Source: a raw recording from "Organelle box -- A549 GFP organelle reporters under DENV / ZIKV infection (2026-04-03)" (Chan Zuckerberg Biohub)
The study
Live human A549 lung adenocarcinoma cells, with one GFP-tagged organelle marker per well, were imaged in 3D on a spinning-disk confocal under four conditions: two uninfected replicate wells, Dengue virus and Zika virus. For this marker there are 18 uninfected fields (wells A1, B1), 8 Dengue fields (C1) and 9 Zika fields (D1).

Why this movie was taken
It is one uninfected control field, from well B1, for comparison with the infected wells; it was not chosen for what it shows. Left: GFP-tagged LAMP1, a lysosome marker, as a maximum projection that may not span the full cell depth (gamma 0.7, fixed contrast; brightest parts can saturate). Right: label-free phase of the same field, one plane, reconstructed from brightfield. Scale 0.352 µm per pixel. There are only 4 frames, at 0, 6, 12 and 18 h after the first; filming began a few hours after virus was added to the infected wells, and this well received none. Cells can move, divide or detach unseen between frames. No bleaching, drift or focus correction was added. Virtual-stain channels are not shown. Fields of one well may overlap and are not independent replicates.

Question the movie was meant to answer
Without virus, what do the LAMP1-GFP signal and the cells' number, shape and arrangement look like over 18 h, and does anything change?

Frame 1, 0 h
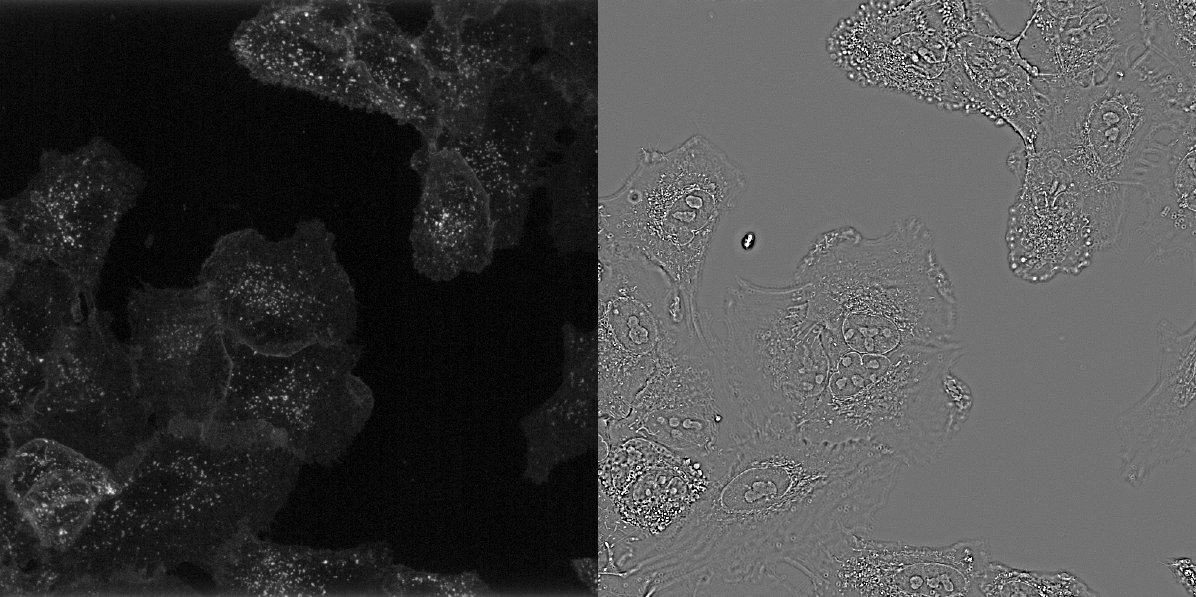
These A549 cells keep a working pool of lysosomes and late endosomes, the compartments that digest endocytosed and autophagic cargo, and LAMP1-GFP marks their limiting membranes. LAMP1 is a heavily glycosylated membrane protein; in other cells, newly made LAMP1 reaches lysosomes either directly from the Golgi or, for much of it, by way of the plasma membrane [PMC13193097], and motors carry lysosomes both ways along microtubules. This uninfected well gives one baseline against which virus-driven changes in lysosomes, shape or cell number can be judged.

At the start the cells look healthy and adherent, in islands that cover a little under 60% of the field. Those bordering the gap spread thin lamellae with ruffle-like patches, and most visible nuclei are intact, with prominent nucleoli. Each cell holds many separate LAMP1 puncta, densest around or over the nucleus and sparser in the lamella, the usual pattern for dispersed lysosomes. A fainter LAMP1 haze fills the cell outlines and sharpens at some cell-cell borders, probably a surface pool, perhaps raised by tagged-protein expression; overlapping or folded membrane would add to it in projection.

The cells are not uniform: a compact, granular, brighter body at the lower left carries two LAMP1 outlines, one lapping over the other, so it is probably two closely packed cells. Their overlap and thickness would by themselves concentrate the signal; stress or a recent division are also possible. One frame cannot say which, nor whether the edges are advancing.

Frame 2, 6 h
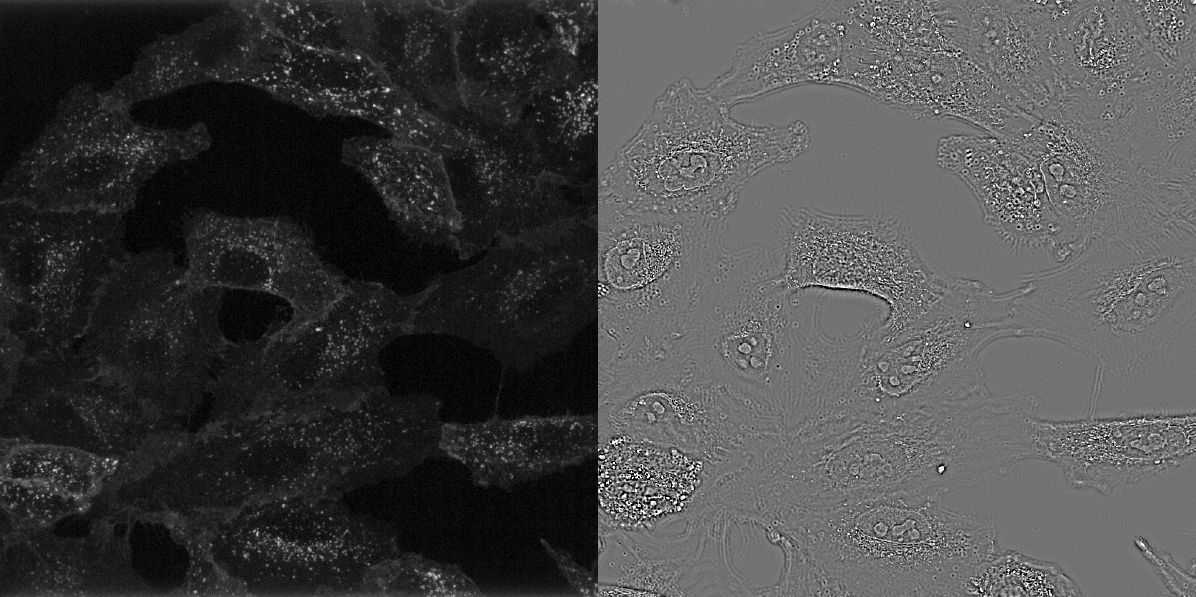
The A549 cells are migrating and spreading, so the separate islands now meet as a loose network around smaller patches of bare substrate; bare area falls from about 42% to 25% of the field. Broad lamellae occupy much of the former central gap, which answers the earlier question about advance, and the spread cells still have intact nuclei. Actin-driven protrusion and new adhesions probably power this, though cells entering from outside or dividing unseen could contribute.

The sheet also loosens locally: a hole of roughly 300 µm² has opened where the central island was continuous, bordered by a smooth, concave cell edge that suggests actomyosin tension. A thin strand spans another gap to the elongated cell at the right, perhaps a retraction fibre or membrane tether.

LAMP1 remains in many separate puncta, mostly around nuclei, with no general collapse or loss, although a cell at the upper right border holds a dense cluster of bright ones. Lysosomes seem to be carried along as cells change shape; individual ones cannot be followed over 6 h. The compact, granular pair remains at the lower left, probably the same cells and still divided by a bright LAMP1 border, making brief pre-mitotic rounding less likely.

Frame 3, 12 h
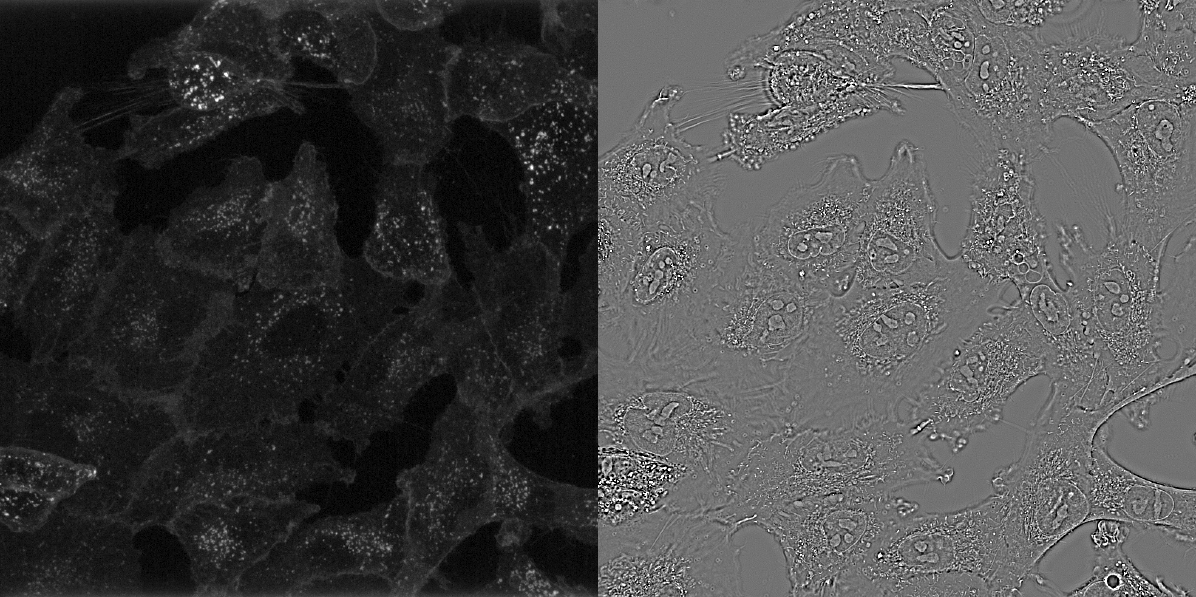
The A549 cells keep rearranging as a loose, motile sheet, closing some gaps while opening others. The hole beneath the central cell at 6 h is now covered, and two cells with intact nuclei extend lamellae from the island into the upper gap. Elsewhere contacts stretch or give way: at the upper left, only straight fibres cross part of the space where cells met before, and at the upper right a gap of roughly 1,100 µm², also crossed by fine fibres, has opened where the sheet was continuous. These are probably retraction fibres left as cell bodies pulled apart. More nuclei are visible, but division and cells entering from outside cannot be separated.

LAMP1 still marks discrete, mostly perinuclear puncta. Two cells stand out with larger, brighter ones: a rounded cell among the upper-left fibres, where thickness would concentrate signal, and a spread cell at the right, where enlarged or clustered lysosomes are likelier. Over the covered area as a whole, bright puncta have thinned by about a fifth since 6 h, while the diffuse LAMP1 haze is unchanged and the puncta are no more blurred. Thinner cells, uniform bleaching or lost focus therefore explain this poorly; a similar number of bright lysosomes shared among more cells is one possibility.

The compact pair persists at the lower left, further weakening the mitosis explanation.

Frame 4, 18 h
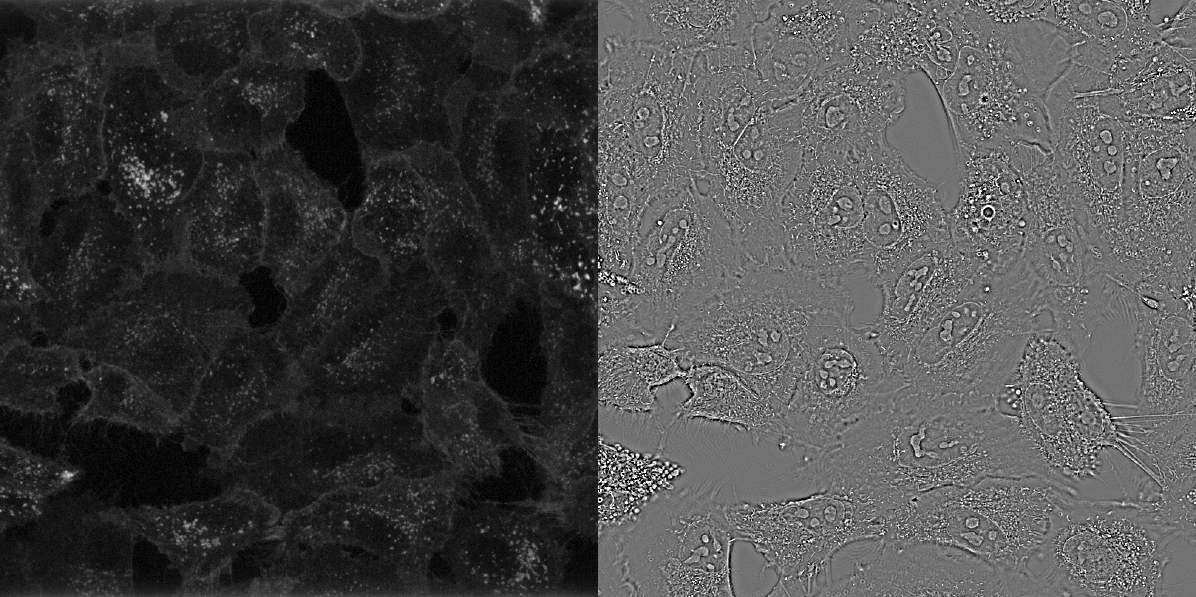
The A549 cells have closed most of the upper gap, leaving an elongated opening of about 700 µm², and now cover about nine tenths of the field, with LAMP1 outlining many contacts, where upright or overlapping membranes would concentrate a surface pool. The right-hand gap of 12 h is filled too. More nuclei are visible, but no clear mitotic figure is caught, so division and immigration remain inseparable.

Closure is still not one-way. A new gap of about 1,400 µm², larger than what is left of the upper one, has opened beside the persistent compact pair at the lower left, with contracted cells along its upper side and fine fibres on both margins. At the right, a narrowed, granular body with two nuclei, probably two cells pressed together, trails straight fibres. Both suggest local contraction and retraction.

The rounded, bright cell among the earlier fibres has probably respread: a flat cell nearby now holds a dense juxtanuclear cluster of bright LAMP1 puncta. If it is the same cell, thickness alone no longer explains its brightness; more LAMP1 or larger, clustered lysosomes are likelier. Most other cells keep scattered puncta, whose density has barely changed since 12 h, so uninfected cells vary widely without a shared move of lysosomes toward or away from the nucleus that the eye can detect.

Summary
A549 cells crawl by pushing out lamellae, holding neighbours at contacts and retracting their rears, while LAMP1-bearing lysosomes and late endosomes move with the cell bodies. At 0 h the cells form islands separated by wide bare substrate, about 42% of the field. By 6 h they have spread into a loose network (25% bare), although a hole has opened inside the central island. At 12 h (19% bare) that hole is covered and cells push into the upper gap, while others pull apart at the upper left and upper right and leave straight fibres. At 18 h the cells form a nearly continuous sheet (9% bare), with a remnant of the upper gap and a larger new gap beside the compact pair at the lower left. Coverage therefore rises through repeated opening and closing, probably driven by actin protrusion and actomyosin contraction. LAMP1 stays in discrete, mainly perinuclear puncta, with a fainter surface-like pool at contacts. A few cells carry coarser or clustered puncta.

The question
The movie answers this partly. Without virus, cell arrangement changes most: islands (0 h) become a network (6 and 12 h), then a sheet (18 h). Three other uninfected fields also fill in over 18 h. By eye, visible nuclei rise from about 15–20 to about 30–35, but division and immigration cannot be separated. Most cells stay flat with intact nuclei, and no widespread death is seen. LAMP1 keeps its punctate pattern in all four frames, with strong cell-to-cell variation and no shared redistribution evident by eye. One shared change is measurable: bright puncta thin out by about 30% per covered area, mostly by 12 h, while the diffuse haze stays level. Loss of focus is slight and too small to explain it, and uniform bleaching or thinner spreading should also have dimmed the haze. Selective bleaching of older lysosomal LAMP1, fewer bright lysosomes per cell or slower delivery to them remain possible. The same trend appears in the three other uninfected fields and in one Dengue and one Zika field, so it should not be read as a virus effect. One field cannot define the normal range or show what virus changes.

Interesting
1. A few cells hold coarse, bright LAMP1 puncta: near the right border at 6, 12 and 18 h, and in the upper-left cell at 12 and 18 h. Very bright cells also occur in other uninfected fields. They may have enlarged lysosomes or more tagged LAMP1. The difference is fairly certain, its cause is not. Endogenous LAMP1 staining, LysoTracker and dextran uptake would help separate these.

2. The compact, granular body at the lower left is probably two closely packed cells, because LAMP1 draws two outlines, and it probably persists for 18 h without spreading. The cells could be stressed, senescent or rich in lipid or lamellar bodies, though A549 cells were shown to form multilamellar bodies after long culture [PMC5085087]. Persistence is moderately sure, identity a guess. Lipid dye, ABCA3, senescence and viability markers would test it.

3. Nuclei roughly double in 18 h while the number of bright LAMP1 puncta in the field rises little, so each cell may hold fewer of them, as if division shared out a slowly growing pool. Measured A549 cycle or doubling times of 21–22 h [PMC4964947, PMC1368995] predict about a 1.8-fold rise, so division could supply most of the new nuclei and immigration is possible rather than required. Confidence is low, because the counts are rough and the field is open. A nuclear reporter with LAMP1, imaged every 10 minutes over a wider area, would test both.

